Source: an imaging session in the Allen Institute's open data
# Somatostatin cells that favour a small patch of moving dots, above all when the mouse runs

Somatostatin (SST) interneurons are often described as the cells that measure how big a stimulus is. They pool excitation from a wide stretch of visual cortex, so large patterns should drive them best. In the mouse described here, the SST cells of primary visual cortex (V1) on average did the reverse. A small patch of moving dots drove them one and a half to two times as strongly as a whole screen of the same dots. When the mouse was running and aroused, the gap grew to between sixfold and tenfold, because the response to the patch was amplified and the response to the full screen stayed as it was.

The response to the lone patch revealed almost nothing about how its dots were moving. Information about motion appeared when dots filled the screen. Some SST cells then preferred orderly motion and others preferred disorder, most clearly in higher visual areas.

## The cells and the experiment

Other work has shown that SST cells in the upper cortical layers mainly inhibit the dendrites of pyramidal neurons. The excitatory synapses onto them strengthen during a train of spikes, so they are recruited by sustained activity. They are in turn inhibited by other interneurons, notably those containing vasoactive intestinal peptide (VIP).

This Allen Institute OpenScope session followed one four-month-old male mouse for 69 minutes. Its SST cells made the calcium indicator GCaMP6f. A two-photon microscope imaged two depths, between 91 and 278 µm, in each of four areas: V1 and the anteromedial (AM), anterolateral (AL) and rostrolateral (RL) areas. Of 84 distinct cell bodies, 67 had a clear signal: 24 in V1, 11 in AM, 24 in AL and 8 in RL. A further 20 apparent cells were second images of a cell at the other depth and are not counted.

The mouse had no task and was free to run. It first saw small gratings that mapped receptive fields, then full-screen gratings, a grey screen and a black screen. Next came 2,024 one-second trials of bright dots moving on black, half a second apart. One trial in five showed only a central patch, roughly 25° across. The rest, called wide field here, filled the screen, with the central dots moving either with the surrounding dots or in another direction. Coherence, the share of dots moving together, was 100%, 60% or occasionally zero. The mouse was still on 82% of trials and clearly running on 11%.

Responses are percentage rises in fluorescence from just before a trial to its last 0.7 s. Calcium from the previous trial is still fading at the start, which lowers responses by a few points and can make a silent cell appear to dip. A little screen light leaked into the microscope. It confirmed that stimulus and imaging clocks agreed to about 20 ms, and it has been subtracted. In the figures, grey bands mark the dots, and error bands and bars are standard errors.

## 1. V1 cells respond more to a patch than to a screen that contains it

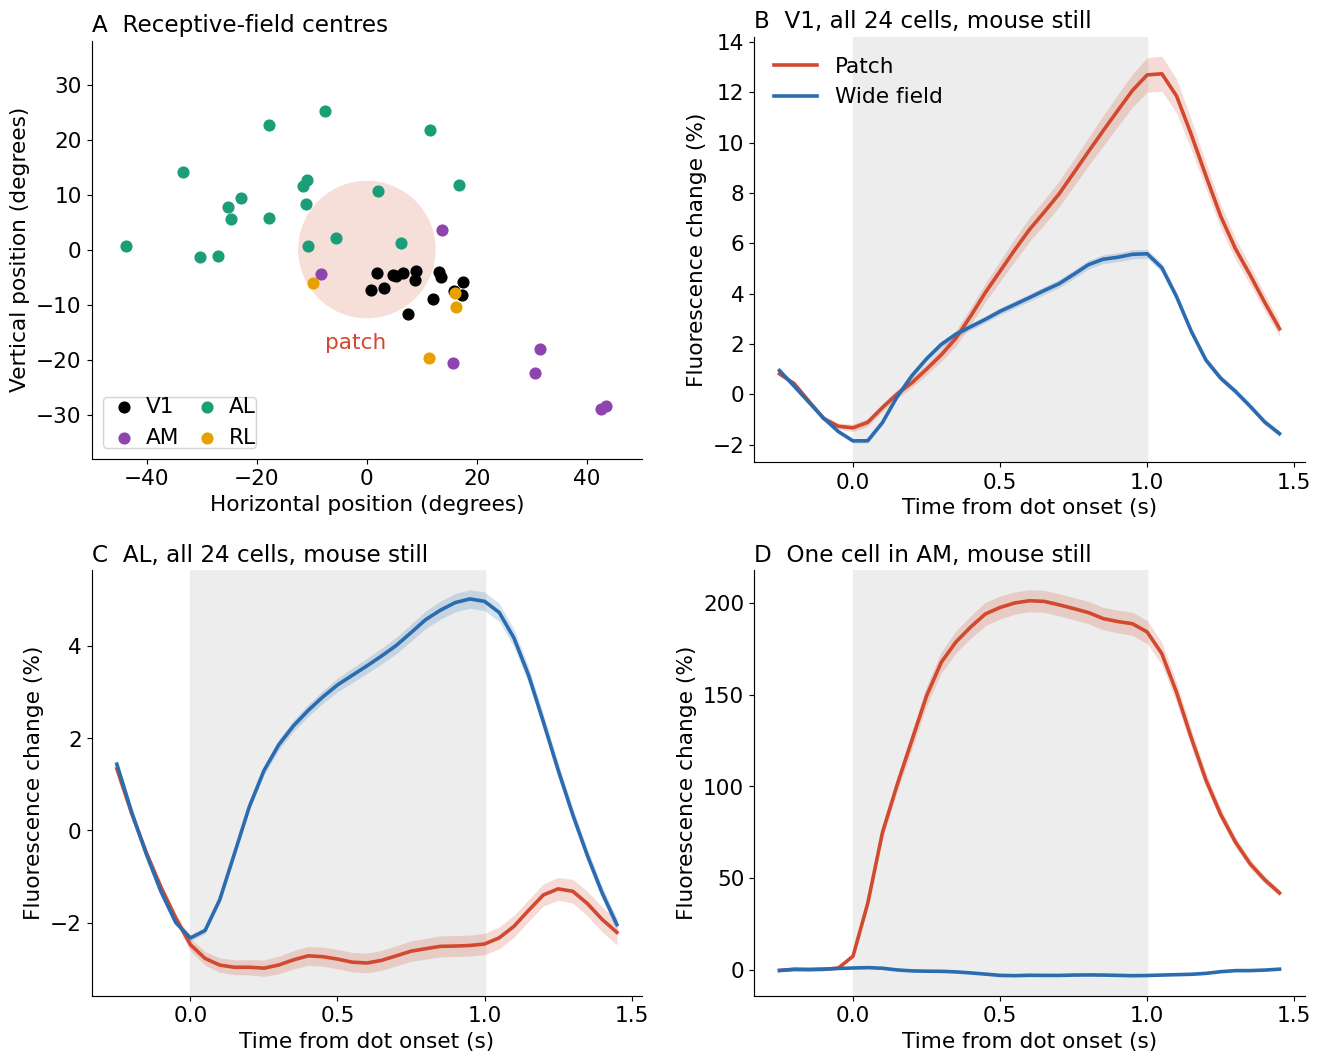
With the mouse still, the average V1 cell responded by 7.6% to the patch and by 4.1% to the wide field (panel B). Allowing for lingering calcium, the patch's advantage was about 1.5-fold. Thirteen of the 24 cells reliably preferred the patch and six preferred the wide field. The thirteen are called patch cells below. The average preference was similar at both depths, 144 and 202 µm. It was weak in the first five minutes of dots (8.9% against 7.3%), when wide-field responses were at their largest.

AL looked like the opposite kind of circuit, with 18 of 24 cells preferring the wide field and one the patch (panel C). RL split six to none in favour of the wide field, and AM five to four in favour of the patch. The areas were not looking at the same place, however (panel A). Well-mapped V1 receptive fields were about 17° wide at half height and lay on or beside the patch. Those in the higher areas were 33° to 37° wide, and many were centred elsewhere. Of 17 cells centred more than 20° from the middle of the patch, 13 preferred the wide field and one the patch. Position may not be the whole story, since AL cells centred within 20° also favoured the wide field, by six to one. They are too few to show that V1 and AL differ in their wiring.

The V1 patch response was slow. It took a median of 0.56 s to reach half its height and was still climbing when the dots vanished. Cells that preferred the wide field reached half height in 0.35 s.

Early work found that SST cells are hardly suppressed by large stimuli. Dipoppa and colleagues (2018) reproduced that result only for gratings poorly centred on the receptive field. Their well-centred cells responded best to gratings 15° to 25° across, about the size of this patch. The likely mechanism is that surrounding dots suppress the local pyramidal cells from which an SST cell draws its drive. The slow climb would suit synapses that strengthen with use. The wide field was also much brighter overall and constricted the pupil, so some of the suppression may begin in the eye.

## 2. In V1, running amplifies the patch response and leaves the wide-field response alone

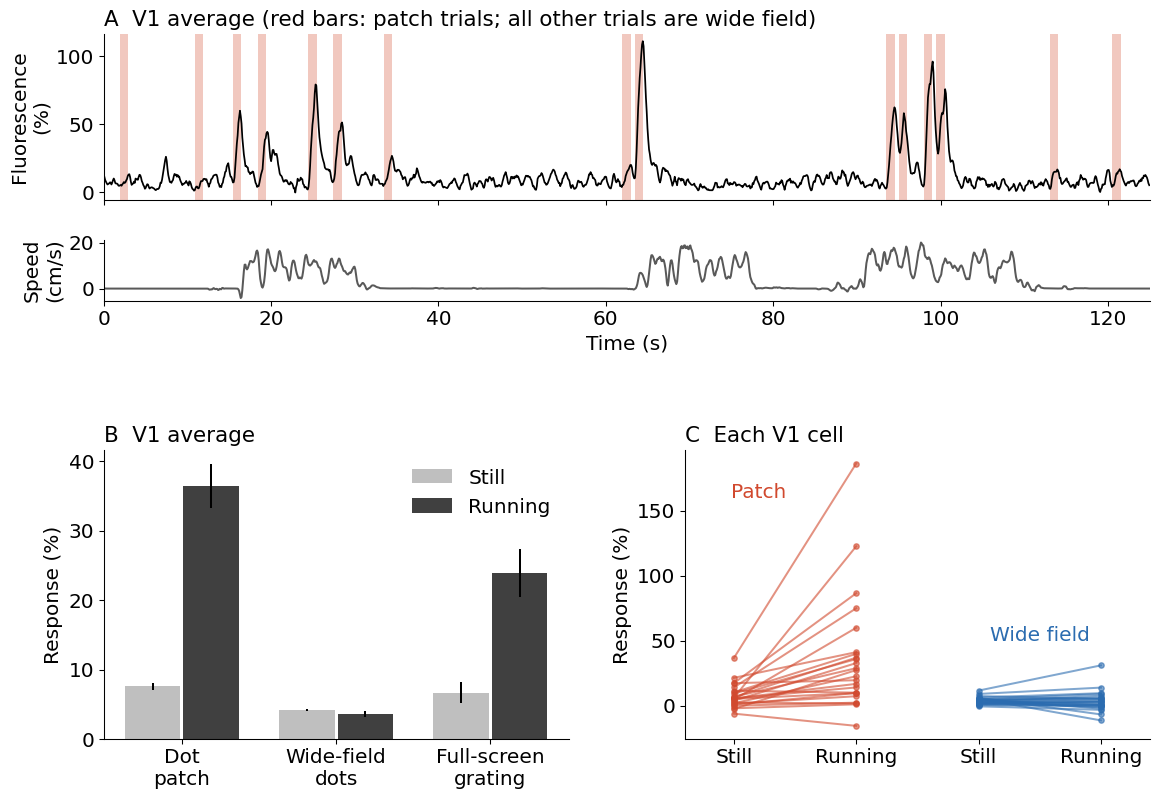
During running the V1 patch response rose from 7.6% to 36%, a factor of 4.8 (95% interval 3.8 to 5.9). The wide-field response was 4.1% at rest and 3.6% during running. That is a tenfold gap in the running mouse, or about sixfold allowing for lingering calcium. The effect is visible in single trials (panel A): large events occur where a patch and a bout of running coincide. Nineteen of the 24 V1 cells increased their patch response reliably. For the wide field, five increased and seven decreased.

The estimate rests on 39 running patch trials from 17 bouts, and it held in both halves of the dot sequence. It also held whether the glow from surrounding tissue was left in or fully removed. Movement of the brain is an unlikely cause, since it would affect both kinds of trial. Running alone did nothing measurable to the V1 average during brief bouts in front of a grey or black screen. Pakan and colleagues (2016) found much the same in darkness, though Dipoppa and colleagues saw a rise on grey.

Gaze and arousal may account for much of the effect. The eye shifts when a mouse runs, which could bring a small patch further into a receptive field. Against still trials with the same eye position, the gain was 2.3-fold, and against those closest in pupil size it was 1.8-fold. Even in the still mouse, the quarter of trials with the widest pupil gave about three times the patch response of the quarter with the narrowest. The fivefold figure thus describes the whole active state.

These cells do not simply ignore large stimuli. Earlier in the session, against a grey background, three bouts of running raised their response to full-screen gratings from 6.7% to 24% (panel B). That is in line with the increase for large gratings that Dipoppa and colleagues reported.

Outside V1, running tended to amplify whichever display a cell already preferred. Five patch-preferring cells in AM and AL, not counting the one described next, raised their patch response from 16% to 118%. The average wide-field response rose from 3.8% to 8.0% in AL and from 5.6% to 20% in AM, where two cells supplied nearly all of the rise. In RL, as in V1, it did not grow.

The simplest guess is that the active state multiplies the visual drive a cell receives, and that a screen of dots leaves the V1 patch cells little to multiply. Running might also strengthen an inhibition that wide-field dots recruit.

## 3. One AM cell is an almost perfect detector of the lone patch

The most selective cell lay in AM, 91 µm deep (first figure, panel D). Its fluorescence roughly tripled when the patch appeared. It exceeded 50% above its resting level on 98% of the 396 patch trials. It did so on none of 1,311 wide-field trials (those not directly after a patch), although each of them put the same kind of dots in the same place. Darkness alone did not drive it: it stayed quiet through two minutes of black screen. It did not need a patch in every setting, though. It fired a few bursts in front of the grey screen, and during running it fired in the gaps between full-screen gratings, falling quiet when each grating appeared.

This cell differed from the V1 patch cells in more than strength. It reached half height in about 0.15 s, more than three times as fast, and then held a plateau. The other four AM cells that preferred the patch were also quick, at 0.16 to 0.29 s. It needed no running, responding by 190% at rest and 289% on the move. Its trial-to-trial fluctuations were only weakly related to those of the V1 patch cells, with correlations of about 0.2.

Such behaviour suggests strong excitation from neurons tuned to small objects, with a veto from the surround. The cell could belong to a distinct SST subtype. It might also be a fast-spiking interneuron, since this mouse line labels a small share of those (Hu and colleagues, 2013). A single cell shows that the selectivity exists, but says little about how common it is.

## 4. Some SST cells prefer coherent motion and others prefer noise

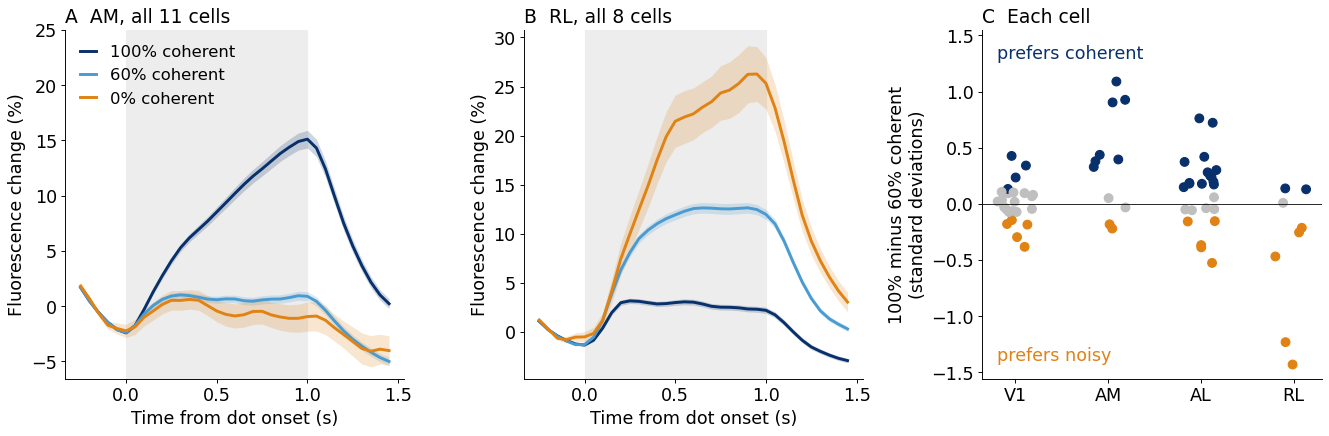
With dots across the screen, 44 of the 67 cells distinguished 100% from 60% coherence. Twenty-seven preferred the fully coherent motion and 17 preferred the noisier version (panel C). These preferences were stable, correlating at 0.94 across cells between the two halves of the dot sequence. They also predicted the responses to the separate zero-coherence trials: cells that favoured 60% over 100% tended to favour no coherence at all.

AM behaved as if it had a high threshold (panel A). Its average response was 11% at full coherence, 0.7% at 60% coherence and about zero with none. A display in which most dots still moved together was therefore barely better than noise. One cell supplied half of the jump, but seven of the 11 preferred full coherence, as did 14 of the 24 in AL. V1 was less sensitive and evenly divided, with four cells on one side and five on the other.

RL ran the other way (panel B). Its average response grew from 2.6% at full coherence to 12% at 60% and 22% at zero. Five of its eight cells preferred noise, and two of them supplied most of the effect. The strongest responded by 2.5%, 50% and 112%, nearly in proportion to the share of stray dots. Mean screen brightness was about the same at each coherence, and the preferences persisted on the trials with least eye movement.

Sit and Goard (2020) found that AM follows coherent motion more closely than the other mouse visual areas they imaged. They also found a bias towards the lower visual field, where most of the mapped AM cells here were looking. These SST cells probably inherit the preference from their pyramidal neighbours, and a threshold, in the cell or in the calcium indicator, could sharpen it. A cell that prefers noise might sum inputs tuned to many directions, or might respond to local flicker. With only eight RL cells, the safe conclusion is that both kinds of SST cell exist. Whether RL as a whole favours noise remains open.

## 5. Direction is read from the wide field, with a few cells sensitive to conflict

Thirty-five cells were tuned to the direction of a uniform wide field. With the same number of presentations of the lone patch, at most two showed signs of tuning to its direction, and none to its coherence. A linear readout of all 67 cells, tested on held-out trials, named one of eight wide-field directions 52% of the time. For the patch it scored 10%, where chance is 12.5%. The patch response seems to signal mainly that something is there. Many of the tuned cells were not driven by the patch, however, and it held only a dozen or two dots, so weak tuning could have been lost in the variability.

The presence of a lone patch was easy to read. Five randomly chosen cells told patch from wide field 80% of the time, ten reached 87% and all of them 99%. Running was about as easy, at 85% with ten cells and 96% with all. Direction needed more cells. For four surround directions, ten cells scored 57%, twenty 69% and all 88%. Eye and pupil movements alone scored 50%, so they may contribute but cannot explain the full result.

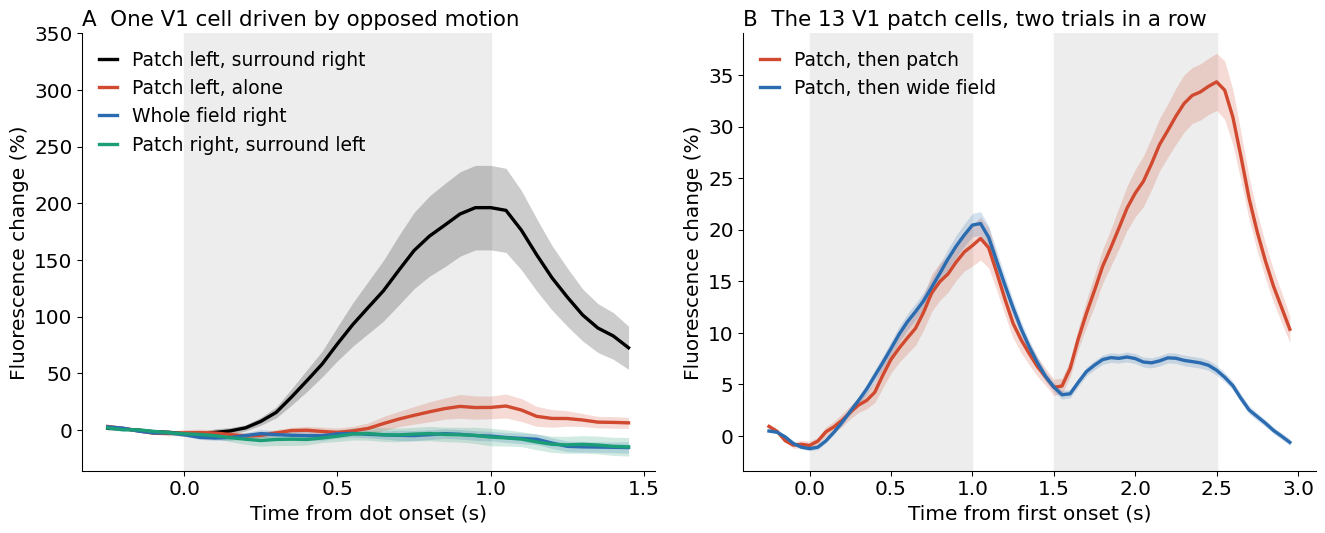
A patch moving against its surround did not stand out for most V1 cells. The patch cells responded by 13% to a fully coherent lone patch, 3.7% when the surround moved with it and 3.3% when the surround opposed it. Their suppression thus depended on the presence of surrounding dots and hardly on relative direction. Seven V1 cells responded less to conflicting motion than to uniform motion, and one or two responded more.

One of these was remarkable (panel A). Its receptive field straddled the edge of the patch. In the still mouse it responded by 123% to a leftward patch in a rightward surround. The leftward patch alone gave 8%, and a uniform field in either direction gave nothing. Swapping the two directions also abolished the response, as did lowering coherence to 60%. Six of the other 27 pairings drove it too, all with a rightward or upward surround, and its best pairing in one half of the trials still gave large responses in the other half. At rest this cell appears to signal particular borders between motions. During running, however, the lone patch was enough to drive it by more than 100%. A plausible guess is that the patch supplies an input that normally falls short, and that either the right surround or the active state lifts it over threshold.

## 6. Cells fluctuate together when they share a preference

With the mouse still, and after allowing for stimulus, pupil and gaze, SST cells shared little of their variability. Trial-to-trial correlations averaged 0.09 within an area and 0.02 to 0.03 between areas. There was no sign of one synchronous blanket of inhibition, although measurement noise dilutes all these values.

Smaller groups stood out. The 13 V1 patch cells correlated at about 0.3 on patch trials. Pairs at different depths were just as correlated, and pairs more than 200 µm apart nearly so. On the same trials, these cells correlated at only about 0.1 with V1 cells that preferred the wide field. This points to a common input of fluctuating strength. The correlation within the group fell to 0.09 on wide-field trials and to about zero in front of a blank screen. The cells were then so quiet that most of their variation was measurement noise, so the fall need not mean that they came uncoupled.

Coherence preference linked cells across areas, but only faintly. After allowing also for the preceding stimulus, whose calcium carries over, pairs in different areas correlated at 0.05 when they had the same preference and 0.02 when they had opposite ones. None of 1,000 shuffles matched that difference. Like-tuned cells may sample a motion pathway that reaches several areas, or may simply follow the same trial-to-trial differences in the dot pattern.

## 7. Responses grow over seconds and shrink over the hour

Repeating the patch did not tire the V1 patch cells (last figure, panel B). In 48 pairs of consecutive patch trials in the still mouse, the second response averaged 19% and the first 11%. Twelve of the 13 cells showed the increase, and no trace of it remained one trial later. Lingering calcium is an unlikely cause, because the second response was as large after a weak first response (19%) as after a strong one (18%).

Synapses that strengthen with use could produce this growth, though they would be expected to link the two responses. Recovery from suppression fits at least as well, since the first patch always followed a wide field and the second followed two seconds of a mostly dark screen. The pupil was nearly 60% larger in area by then too. A general gain in light sensitivity fits less well, because cells that preferred the wide field reached the same level whichever trial came before.

Over the 51 minutes of dots, the 34 cells that preferred the wide field lost half their response, from 9.8% in the first ten minutes to 5.0% in the last. Thirty of them declined, and the fall persisted at matched pupil size. Their resting brightness also dropped by about a quarter, so bleaching or a drift in focus probably explains part of it, with habituation a candidate for the rest. The V1 patch cells weakened too, from 15% to 9%. The AM patch detector rose above 200% midway and ended about where it began, at 156% against 164%.

## What this suggests about the circuit

In this one mouse, SST cells did not carry a single signal for stimulus size. A V1 group responded slowly and jointly to an isolated patch, most of all in the active animal, while cells in higher areas divided wide-field motion into orderly and disorderly kinds. No pyramidal or VIP cells were recorded, so the mechanisms above are inferences. If these calcium signals translate into inhibition, the V1 dendrites that represent a lone moving patch receive far more of it during running than those viewing a screen full of dots. That would fit a view of SST cells as a brake that tracks local excitation, whatever the size of the stimulus behind it.

